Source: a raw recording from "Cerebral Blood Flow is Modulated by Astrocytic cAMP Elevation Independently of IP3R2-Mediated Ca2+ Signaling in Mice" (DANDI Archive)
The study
Astrocytes wrap the brain's blood vessels. The authors ask whether raising astrocyte cAMP changes vessel diameter, and whether that needs calcium release through IP3R2. In test mice, cortical astrocytes express bPAC, a bacterial enzyme that makes cAMP under blue light.

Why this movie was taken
It is one of many recordings, from the control group for the bPAC mice. Female, about 12 weeks, awake; somatosensory cortex from above, one-photon macroscope. The file metadata list an Itpr2 (IP3R2) mutant strain, so the exact genotype is unsure. Albumin-mScarlet labels blood plasma, so surface vessels are bright. Left: fluorescence. Right: smoothed change from the first 14 s (grey none, white brighter, black dimmer; ±5%). Bright lines along both walls mean widening, dark lines narrowing; one of each means movement. Blue light is on 14.2-15.2 s; its leak into the camera can dim all vessels then. The clip is a 0-89.4 s excerpt, 150 frames about 0.6 s apart, each averaging 3 raw frames. Sideways shifts and broad brightness changes were corrected; slow, even vessel brightening can come from background bleaching. Scale not recorded; the view may be rotated or mirrored.

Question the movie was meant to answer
In a control mouse, do surface vessels change in width or brightness around a 1 s blue-light pulse, and if so where and when?

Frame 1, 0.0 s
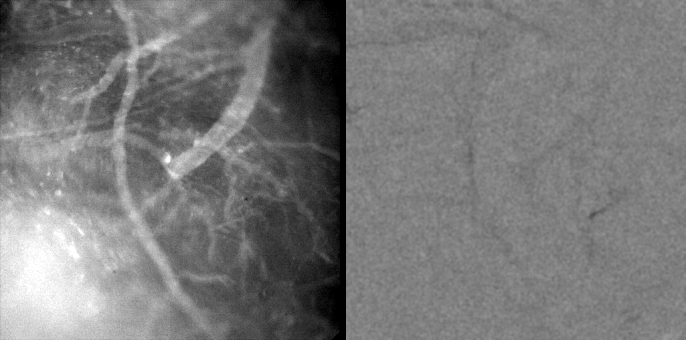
Plasma carrying albumin-mScarlet fills the vessels on the cortical surface, so the fluorescence outlines each lumen rather than the wall itself. The long, smooth vessel of even calibre that crosses the others is probably a pial artery. The broad trunk that fine branches converge on is probably a vein, though flow direction, which would settle this, is not visible. In arteries, smooth muscle sets the diameter: calcium-driven contraction narrows the lumen, while relaxation, promoted by cAMP within the muscle, widens it. Veins have little muscle and change width less. Astrocyte endfeet wrap vessels inside the cortex and lie beneath those on the surface, and may signal to the muscle.

In the test mice, blue light would make bPAC raise astrocyte cAMP. This control asks what the vessels do when that step should be missing, from spontaneous activity in an awake animal or from the light itself.

The light has not come on yet, and the vessels sit close to their resting average. The putative artery carries only a faint, broken dark line along its edge, probably from slight narrowing or displacement, since resting arteries constantly fluctuate in tone. A small branch beside the trunk is dark along its lumen. Red cells exclude the plasma label, so it probably holds more of them at this moment.

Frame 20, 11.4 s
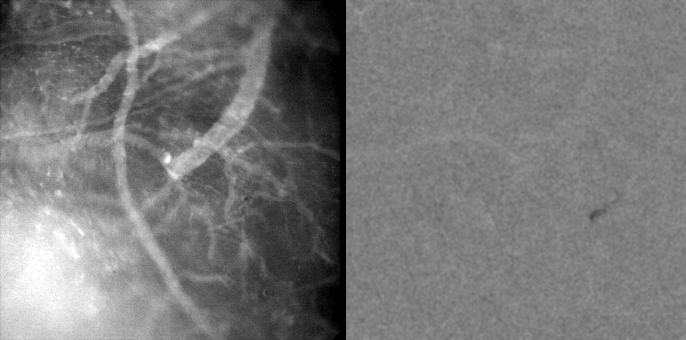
The putative artery is spontaneously active before the light. At 1.8-2.4 s bright lines lie along both walls of its upper and middle course, a widening of roughly 4-5%, probably from momentary relaxation of its muscle. A broad vessel passing behind its middle dims at 2.4 s, perhaps with more red cells. By 3.6 s the artery is only displaced, one wall bright and the other dark, and by 11.4 s it is back near its average.

In the fine network beside the trunk, plasma and red cells take different paths. A thin limb arriving from the artery's side lights up at 4.2 s as far as its junction with the small branch. The branch then turns from dark to bright, peaks at 5.4 s and is dark again by 7.2 s, apart from a flicker at 8.4 s. The joining segment, which meets the branch at the same junction, meanwhile goes dark, and its dark patch moves away from the junction into a side arm by 5.4 s. Red cells exclude the plasma label, so plasma from the limb probably enters the branch while red cells travel down the segment. The branch's dimness is partly relative, because the bright episode raises its own baseline. Such swings set the background for judging any response to light.

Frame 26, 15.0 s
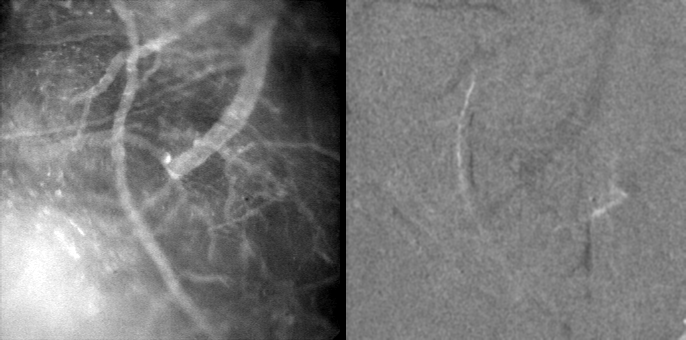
While the blue light is on, the putative artery changes its bend, with at most slight widening. At 14.4 s neither wall stands out. By 15.0 s a long bright line marks one wall of the middle course with a shorter dark line opposite, while the upper end has moved slightly the other way. This onset, within a fraction of a second, fits local tissue motion or a small startle in the awake mouse better than a slow cAMP signal relaxing muscle, and opposite shifts of the upper and middle course also appeared at 3.6 s without light. The faint dimming of the venous trunk during the pulse, shared by the artery's upper lumen at 14.4 s, is probably light leak, not narrowing or loss of plasma.

In the fine network, plasma-rich and red-cell-rich blood trade places. The joining segment is bright at 12.6-13.2 s while the branch is dim; during the light the branch is bright and the segment dark. Uneven splitting of red cells at their junction could explain this. Its timing matches the light, but a comparable swing came at 4.2-5.4 s, so a light effect is unproven.

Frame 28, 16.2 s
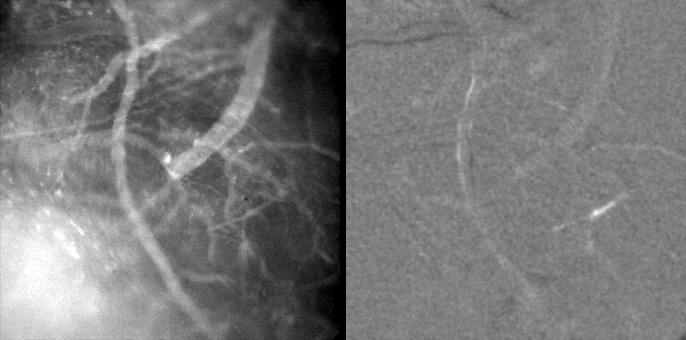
With the light off, the putative artery stays displaced, and its upper stretch may be starting to widen. At 15.6 s one wall is still bright and part of the other dark, as in a sideways shift. By 16.2 s the dark line has shortened, and bright lines briefly flank the lumen along a short upper stretch. Slight relaxation of the muscle there is possible, but 1.8 s looked similar without light, and further down the lumen is only faintly brighter.

The venous trunk loses its dimness once the pulse ends and is slightly bright by 16.2 s, which supports light leak. A side vessel near it also brightens faintly, perhaps from fewer red cells or the brightness correction.

The small branch brightens strongly, with the limb leading into it faintly bright as well, while the joining segment recovers from dark to near or just above its average. Plasma arriving through the limb and passing mainly into the branch fits this, as it did before the light. A thin dark line beyond the artery could be narrowing or tissue movement.

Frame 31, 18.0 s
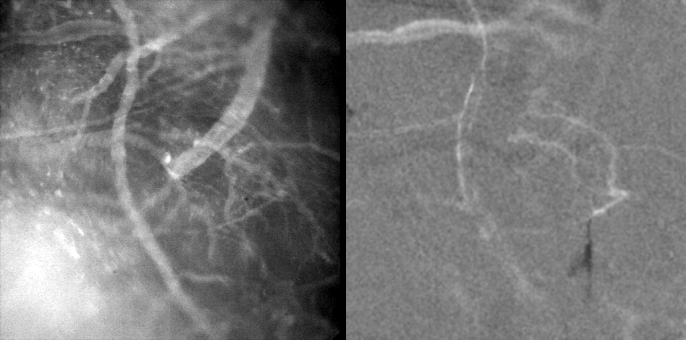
The putative artery widens briefly after the light, then partly recovers. The hint at 16.2 s grows: bright lines flank the lumen along its upper course by 16.8 s, and at 17.4 s the upper and middle course is roughly 9% wider, the lower stretch only about 2%. By 18.0 s one wall has faded and about two thirds of the widening remains. The lumen brightens as well, so this is not just blurred walls. Its muscle probably relaxed for a second or two, on top of the shift in bend. A side vessel meeting its lower course and a thin vessel beyond the trunk brighten in step, so arterial branches may dilate too. Without bPAC, arousal, seeing the light or spontaneous fluctuation could explain this; one trial cannot separate them.

The broad vessel passing behind the artery's middle dims from 16.8 to 18.0 s, as at 2.4 s, probably with more red cells as inflow rises.

In the fine network, plasma-rich blood advances from the limb through the small branch to the next bend, then toward and apparently across the trunk, while the forked far end of the joining segment darkens, probably with red cells diverted into it.

The vessel crossing the artery's upper end changes from a dark line to a bright and dark pair, then brightens across its width. Narrowing alone no longer fits; movement followed by changed blood content is likelier.

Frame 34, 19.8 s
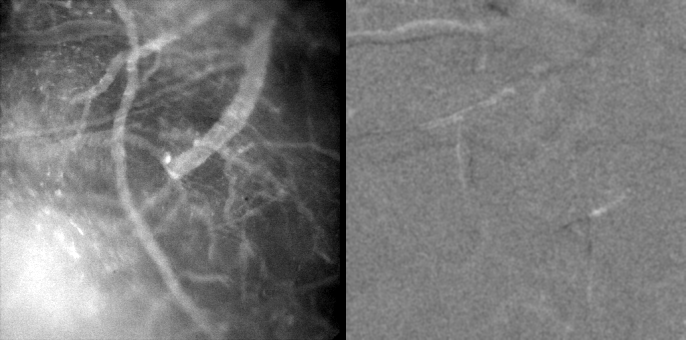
The putative artery loses its brief widening and returns close to its resting calibre within about 4 s of the light ending. By 18.6 s mainly one wall is bright. At 19.2 s a faint dark line lies along the opposite wall of the lower stretch, and by 19.8 s only short remnants remain. The muscle has probably regained its tone, leaving a small sideways shift. The vessel crossing its upper end now has a dark edge beside its bright one, so some displacement has returned there too.

A thin vessel crossing the artery lower down probably carries a plasma-rich stretch: its brightness strengthens up to the crossing at 18.6 s, then extends beyond it by 19.2 s and further by 19.8 s, while the part behind fades. This suggests flow direction, though uneven mixing could also shift the pattern. The broad vessel passing behind the artery's middle is darkest at 18.6 s, about a second after the artery was widest, then recovers; blood richer in red cells probably followed the dilation.

In the fine network, the bright path toward the trunk fades by 19.2 s and the joining segment's dark fork shrinks, so that earlier redistribution is largely over. Only the small branch stays bright.

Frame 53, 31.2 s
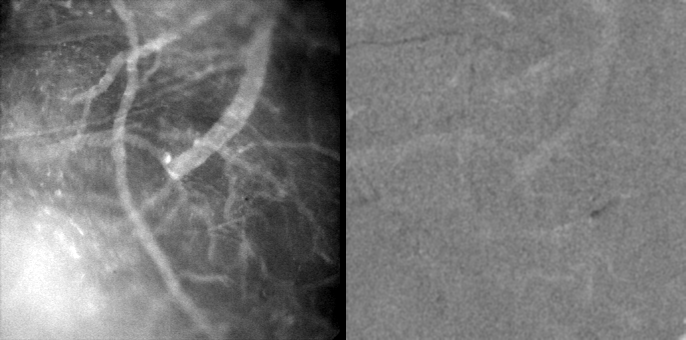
The putative artery settles into small, reversible swings around its resting calibre, with no sustained dilation or constriction after the light. One wall is bright along its middle stretch at 21.6 s and again at 29.4 s, with the opposite wall brighter further up, while a thin dark line marks one wall at 23.4 and 27.6 s. Shared tissue movement or a slight change in the artery's bend probably contributes. Slow rhythmic muscle tone, known in awake arteries, could too. The vessel crossing its upper end fills strongly with plasma-rich blood at 22.2-22.8 s while the artery's calibre stays at rest, so that vessel's blood content can change without arterial widening.

In the fine network, the small branch stays plasma-rich until 21.6 s, then darkens by 22.2-23.4 s as the joining segment brightens, again in opposite senses. The branch stays mostly dark to 31.2 s apart from a short bright spell at 27.6-28.2 s, while the segment swings between dark and near average, so these changes continue without light.

By 31.2 s the venous trunk is faintly brighter across its width without bright wall lines, fitting background bleaching or more plasma rather than widening.

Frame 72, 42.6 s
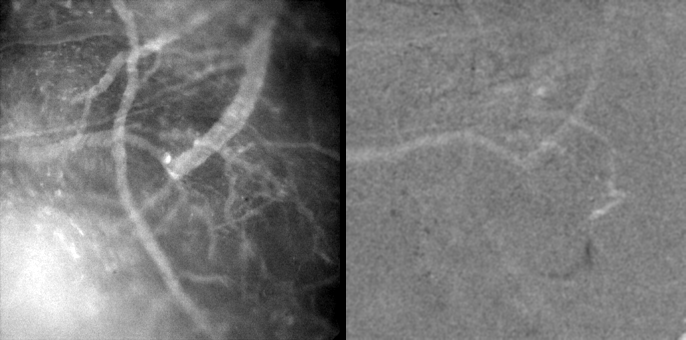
The fine network again redistributes red cells and plasma, 16-27 s after the light ended, while the putative artery stays near its resting calibre, dipping slightly at 36.0 s. The limb and the near part of the joining segment are bright at 34.8 s, the small branch begins to brighten at 35.4 s, and by 36.0 s the whole branch and the bend beyond it are bright. The forked far end of the joining segment darkens from 35.4 s, and by 37.2 s its dark patch has moved away along the side arm. Plasma from the limb therefore probably enters the branch while red cells leave by the segment, splitting unevenly where these vessels meet, in the same order as before and after the light. The branch stays bright to 39.6 s, is dim at 40.8 s and bright at 42.6 s. This recurrence weakens any link to the light, and changes lasting seconds suggest a shifting split more than one passing stretch of plasma.

The vessel crossing behind the artery's middle brightens at 37.2 s, fades by 40.2 s, then brightens again at 42.6 s, right up to the venous trunk's tip. Brightness continues along the artery-facing side of the trunk without a dark opposite wall, fitting plasma-rich blood entering from a tributary and staying in its own laminar stream. That supports a vein, and drainage from the fine network now looks likelier, though overlapping vessels could mislead.

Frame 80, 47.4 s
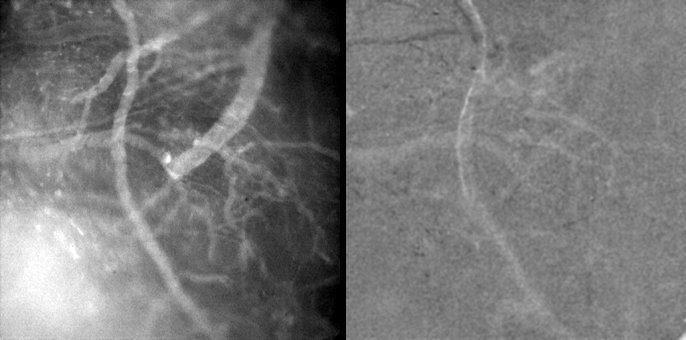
Plasma-rich blood from the tributary runs along the artery-facing side of the trunk as a separate stream, good evidence that the trunk is a draining vein. At 42.6 s this stream is already bright along the trunk's visible length, and it persists to 45.0 s while the trunk's other side stays near its average. At 45.0-45.6 s more of the trunk's width brightens faintly. Because the far side does not rise and fall with the tributary, that blood more likely comes from another input than from mixing. Bleaching would not pick out one side of a vessel. The tributary dips at 45.6 s but is bright again at 46.2 s.

The putative artery then changes abruptly, about 32 s after the light. By 46.8 s faint bright lines flank part of its course; at 47.4 s one wall is clearly brighter than the other, and the lower stretch is brighter across its width. Widening of roughly 5% along its middle plus a shift in bend is likely, perhaps from arousal or movement. A neighbouring vessel's dark line supports some displacement.

In the fine network, the small branch stays plasma-rich from 44.4 to 46.8 s, then returns near baseline by 47.4 s, another swing without light.

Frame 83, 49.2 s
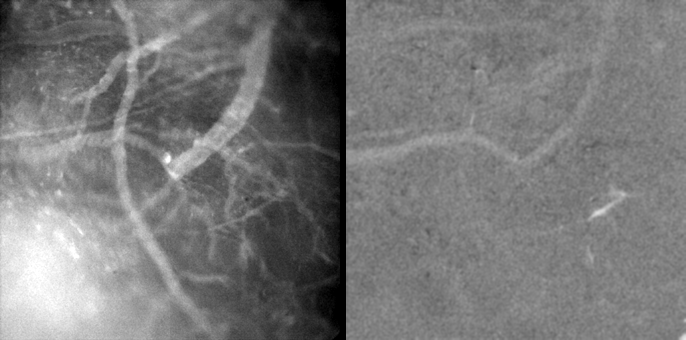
The putative artery gives up most of its abrupt change within one to two seconds. By 48.0 s its brighter wall line is fainter, though its middle still looks slightly wide, and by 49.2 s only a short bright streak remains. A brief, slight relaxation of its muscle together with a movement would fit; nothing lasting follows.

Plasma-rich blood probably reaches the trunk from two inputs. At 48.0 s the trunk's brightness lies more toward its side away from the artery and continues past its tip into a thin vessel below. By 49.2 s the tributary crossing behind the artery is bright up to the tip, and the brightness continues as a narrower band on the trunk's artery-facing side. Separate laminar streams would do this, strengthening the vein reading.

In the fine network, the small branch goes from slightly dark at 48.0 s to strongly bright at 49.2 s, when its lumen stands out in the fluorescence itself. Red cells have probably thinned out or bypassed it, 34 s after the light.

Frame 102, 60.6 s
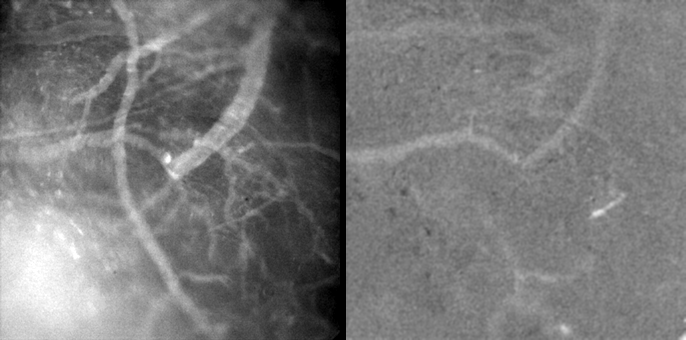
Plasma-rich blood keeps arriving at the trunk in irregular pulses, while the putative artery shows no sustained change 45 s after the light. The tributary is faint at 51.0 s, bright at 52.2 s, fainter at 54.0 s, bright at 54.6-55.2 s, faint from 55.8 to 58.2 s apart from a small rise, and strongly bright at 60.6 s. These intervals of a few seconds have no fixed period. At 54.6-55.2 s the trunk brightens on both sides, so its other input is plasma-rich at the same time; at 60.6 s only the artery-facing side is bright. Bleaching would not reverse like this, and the trunk lacks paired wall lines.

The small branch cycles too: it is bright to 53.4 s, dark at 54.0-55.2 s, bright at 55.8-57.0 s, dark at 57.6 s and bright again by 60.0-60.6 s. The joining segment is also fairly bright during several of these spells, so no consistent order between the two can be read here.

The putative artery has one bright wall at 58.8 s, mostly gone by 60.6 s, probably another small displacement. The side arm running from the artery's lower course to the joining segment brightens faintly at 60.6 s along with the adjacent arterial edge, perhaps from more plasma or local movement.

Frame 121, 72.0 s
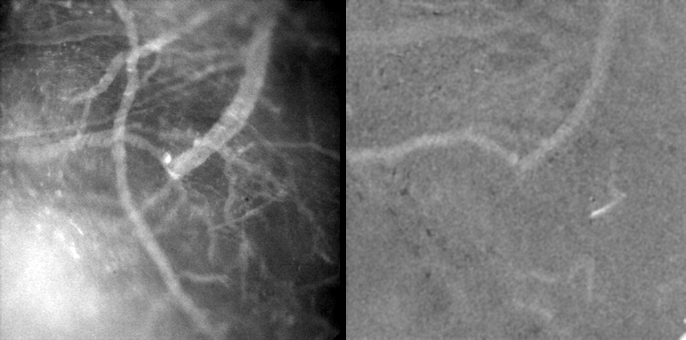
The trunk keeps receiving plasma-rich blood. At 62.4 s the tributary has faded to about half while the trunk stays fairly bright on both sides, which fits a second input. The tributary refills within about a second: by 63.6 s it is strongly bright, and the trunk's artery-facing side peaks in the same moment while the far side stays faint. This again shows the tributary's blood keeping its own stream in a draining vein. Both vessels then fluctuate around a fairly bright level to 72.0 s. Some of this lasting brightness may be bleaching.

The side arm on the putative artery's lower course and the joining segment it connects to go from bright to dark by 64.8-66.6 s and bright again at 72.0 s. That makes changing red-cell content likelier than local movement. The small branch dims at 61.8-62.4 s, is bright by 64.2-66.6 s while arm and segment are dark, fades at 70.2 s and returns at 72.0 s, now together with them. Opposite swings are therefore common but not the rule.

The putative artery shows a thin bright wall line at 70.2 s and its lower stretch brightens faintly; both mostly fade by 72.0 s. Small movement or slight, brief widening is likely, with no sustained change 57 s after the light.

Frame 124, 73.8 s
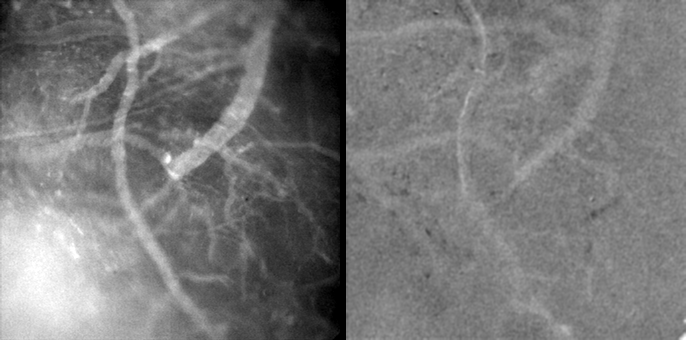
The putative artery changes abruptly again, 58 s after the light, much as it did at 47.4 s. Faint bright lines appear on both sides of part of its middle stretch at 72.6 s. By 73.2 s one wall is clearly bright with a fainter dark line opposite, and the lower stretch is brighter across its width; this persists at 73.8 s. A sideways shift dominates, perhaps with slight widening as the muscle relaxes. An awake mouse moving or becoming aroused could cause both. Recurring without light, such an episode makes the response after the pulse look less specific.

Plasma-rich blood in the tributary gives way to more red cells: it stays bright to 72.6 s, then fades by 73.8 s. The trunk dims at 73.2 s but brightens again at 73.8 s, so another input may be supplying it, although tissue movement could contribute.

The small branch swings from strongly bright to slightly dark within about 2 s, and the side vessel on the artery's lower course also fades, fitting returning red cells.

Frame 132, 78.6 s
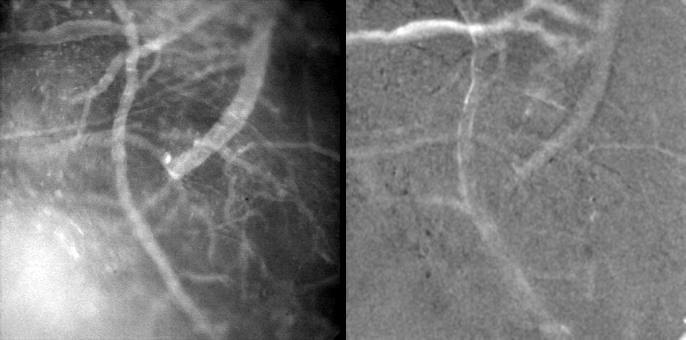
The putative artery widens along its upper and middle course, the clearest such change since the pulse, but about 63 s after the light. The slight widening of 73.2 s is gone by 74.4 s, while the displacement takes until about 75.6 s to fade. At 76.8 s a bright line marks one wall as the vessel shifts again and widens by some 4-6%; by 78.0 s both walls are bright, more distinctly at 78.6 s. The muscle probably relaxed on top of another change in bend, from arousal or spontaneous tone, and a side vessel lower down also brightens.

The vessel crossing the artery's upper end fills strongly with plasma-rich blood: it brightens by 76.2 s, dips, then brightens past the crossing into branches toward the trunk by 78.6 s. It may be another venous tributary.

The earlier tributary is bright to the trunk's tip until 76.2 s, then fades as the artery widens, perhaps with more red cells arriving. The trunk's far side brightens at 77.4-78.0 s from another input while its artery-facing side dims, and a thin dark edge suggests slight displacement. The small branch is strongly plasma-rich from 75.0 to 77.4 s, with its connected path outlined at 76.2 s, then turns slightly dark at 78.0 s.

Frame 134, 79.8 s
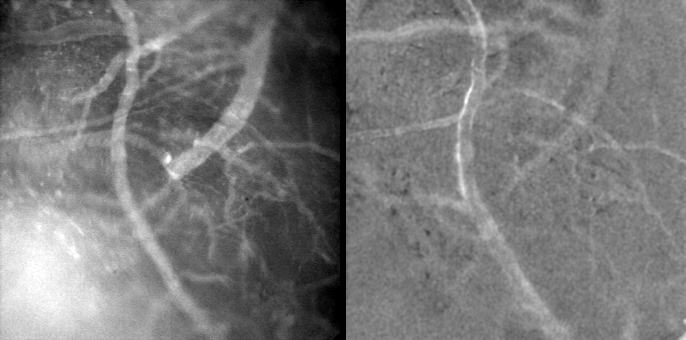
The putative artery now widens along most of its visible course, the broadest and clearest dilation in the recording, though about 64 s after the light. Bright lines strengthen on both walls from 79.2 s, and by 79.8 s the upper and middle course is roughly 10% wider, with a smaller change, about 3%, in the lower stretch. One wall is much brighter than the other, so some sideways shift is superimposed. Growth over about 3 s without reversal fits relaxing muscle better than the abrupt jumps at 47.4 and 73.8 s, perhaps from arousal or spontaneous tone.

The thin vessel meeting the artery's middle gains faint paired wall lines, so it probably widens too and may be an arterial branch rather than only a crossing vessel. Fine vessels that cross the trunk also brighten, as they tend to whenever the artery widens, so they are probably dilating arterial branches.

The probable veins behave differently. The vessel crossing the artery's upper end fades sharply by 79.2 s. The tributary is faintly bright before its crossing with the artery at 79.2 s, but not near the trunk, and is dark along its length by 79.8 s. The trunk dims too. Red cells are probably returning there as arterial inflow rises.

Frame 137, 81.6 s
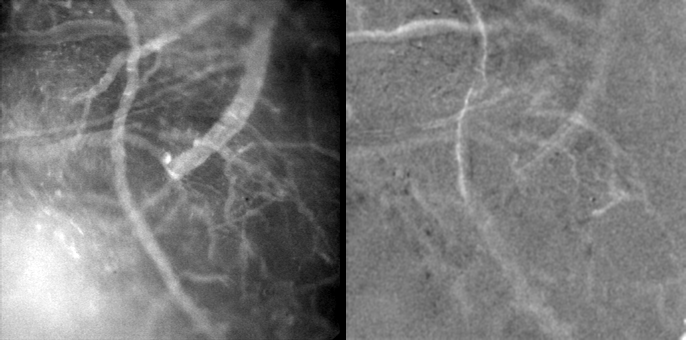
The putative artery gives up about half of its widening within 2 s, as its muscle probably starts to regain tone. Both walls are still bright at 80.4 s, including the lower stretch. By 81.0 s the middle wall facing the trunk has faded, mainly because the vessel has also shifted; the artery is still some 8% wider than at rest. By 81.6 s that side carries a faint dark line, the lower stretch is only diffusely bright, and roughly 5% of widening remains on top of the shift. This dilation has lasted about 5 s, longer than the one after the pulse, and it needed no light.

The thin vessel meeting the artery's middle loses its paired lines while brightness appears beyond the artery, curving toward the trunk. That favours a crossing vessel carrying plasma-rich blood, as at 19.8 s, over the arterial branch I suggested.

The tributary stays dark to 81.0 s, then recovers as the artery narrows. Plasma-rich blood refills the vessel crossing the artery's upper end, strongest before the crossing. The trunk brightens at 80.4 s away from the artery-facing side, fitting a separate laminar stream. The small branch brightens from a spot at 80.4 s and joins a bright bend by 81.0 s, another unprompted swing.

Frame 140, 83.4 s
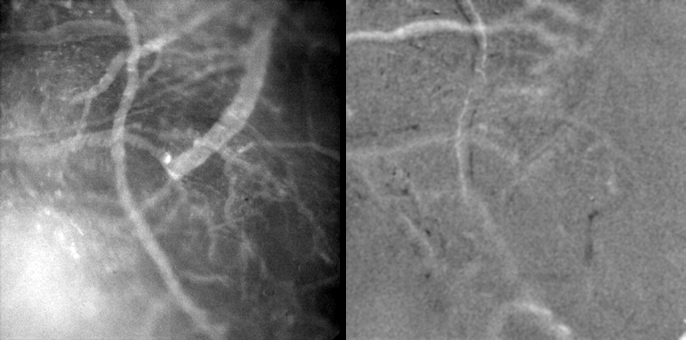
The putative artery's dilation is over, and what remains is mostly displacement. A dark line strengthens along its trunk-facing middle wall from 82.2 s opposite the bright wall, while near its upper end the polarity is reversed by 83.4 s. Opposite shifts along one vessel fit a slight change in bend or local tissue movement better than narrowing, and the muscle has probably regained resting tone.

Plasma-rich blood redistributes among the probable veins. The thin crossing vessel brightens beyond the artery at 82.2 s, then fades behind, consistent with flow toward the trunk. By 82.8 s the upper crossing vessel's branches and the tributary brighten, while the trunk dims, probably with more red cells before the new plasma arrives.

The small branch loses its brightness by 82.8 s and a nearby branch darkens at 83.4 s, again suggesting red-cell return. A curved vessel meeting the artery's lowest visible part brightens strongly, but overlap hides whether they connect.

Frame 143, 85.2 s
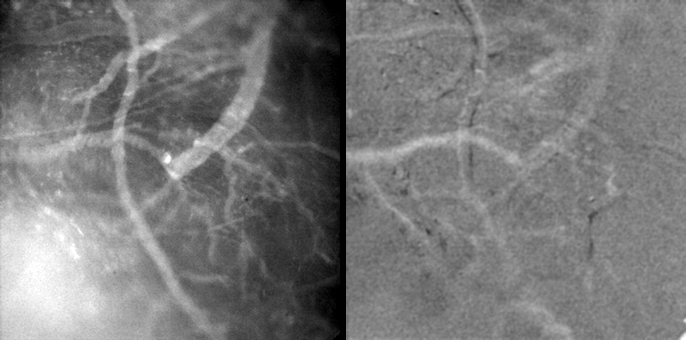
A new wave of plasma-rich blood moves into the trunk, supporting my reading at 83.4 s that its dimming came before fresh plasma arrived. The tributary brightens steadily on both sides of its crossing with the putative artery and by 85.2 s is strongly bright to the trunk's tip. The trunk is already faintly brighter along much of its length at 84.0 s and clearer at 84.6 s. Because this happens before the tributary peaks, a second input is likely. The upper crossing vessel fades as brightness shows up in branches nearer the trunk, so plasma there may be draining the same way.

The putative artery stays displaced rather than dilated, 70 s after the light. Its bright middle wall fades while the dark line opposite persists, so slight narrowing as its muscle regains tone is possible, but a residual shift would also fit. The curved vessel at its lower end loses most of its brightness, probably as red cells return.

In the fine network, one branch stays dark and red-cell-rich while the segment next to it remains bright, again suggesting uneven splitting.

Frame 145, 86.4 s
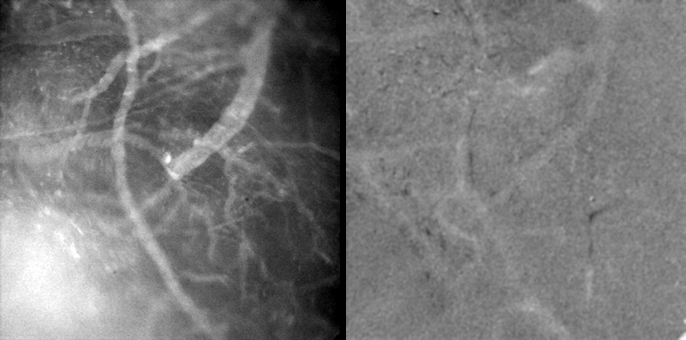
The plasma-rich wave clears from the tributary within about 1.2 s, and its trailing edge appears to move toward the trunk. At 85.8 s the part of the tributary farthest from the trunk has already dimmed while the stretch beyond the artery crossing stays bright. By 86.4 s almost all of it is back near baseline, probably because blood richer in red cells has followed, and the trunk's artery-facing side, where the tributary's stream runs, has dimmed as well. This order gives flow from tributary to trunk and supports a draining vein. The rest of the trunk keeps a faint brightness, and branches near its upper part also stay bright, so other inputs may still be supplying plasma.

The putative artery is still displaced rather than dilated, 71 s after the light. The dark line on its trunk-facing middle wall persists, and the opposite wall is bright again by 86.4 s. That pairing favours a sideways shift over the slight narrowing I considered at 85.2 s.

In the fine network, the bright segment next to the dark branch fades by 86.4 s, while the branch's far end brightens. The dark branch itself probably remains rich in red cells.

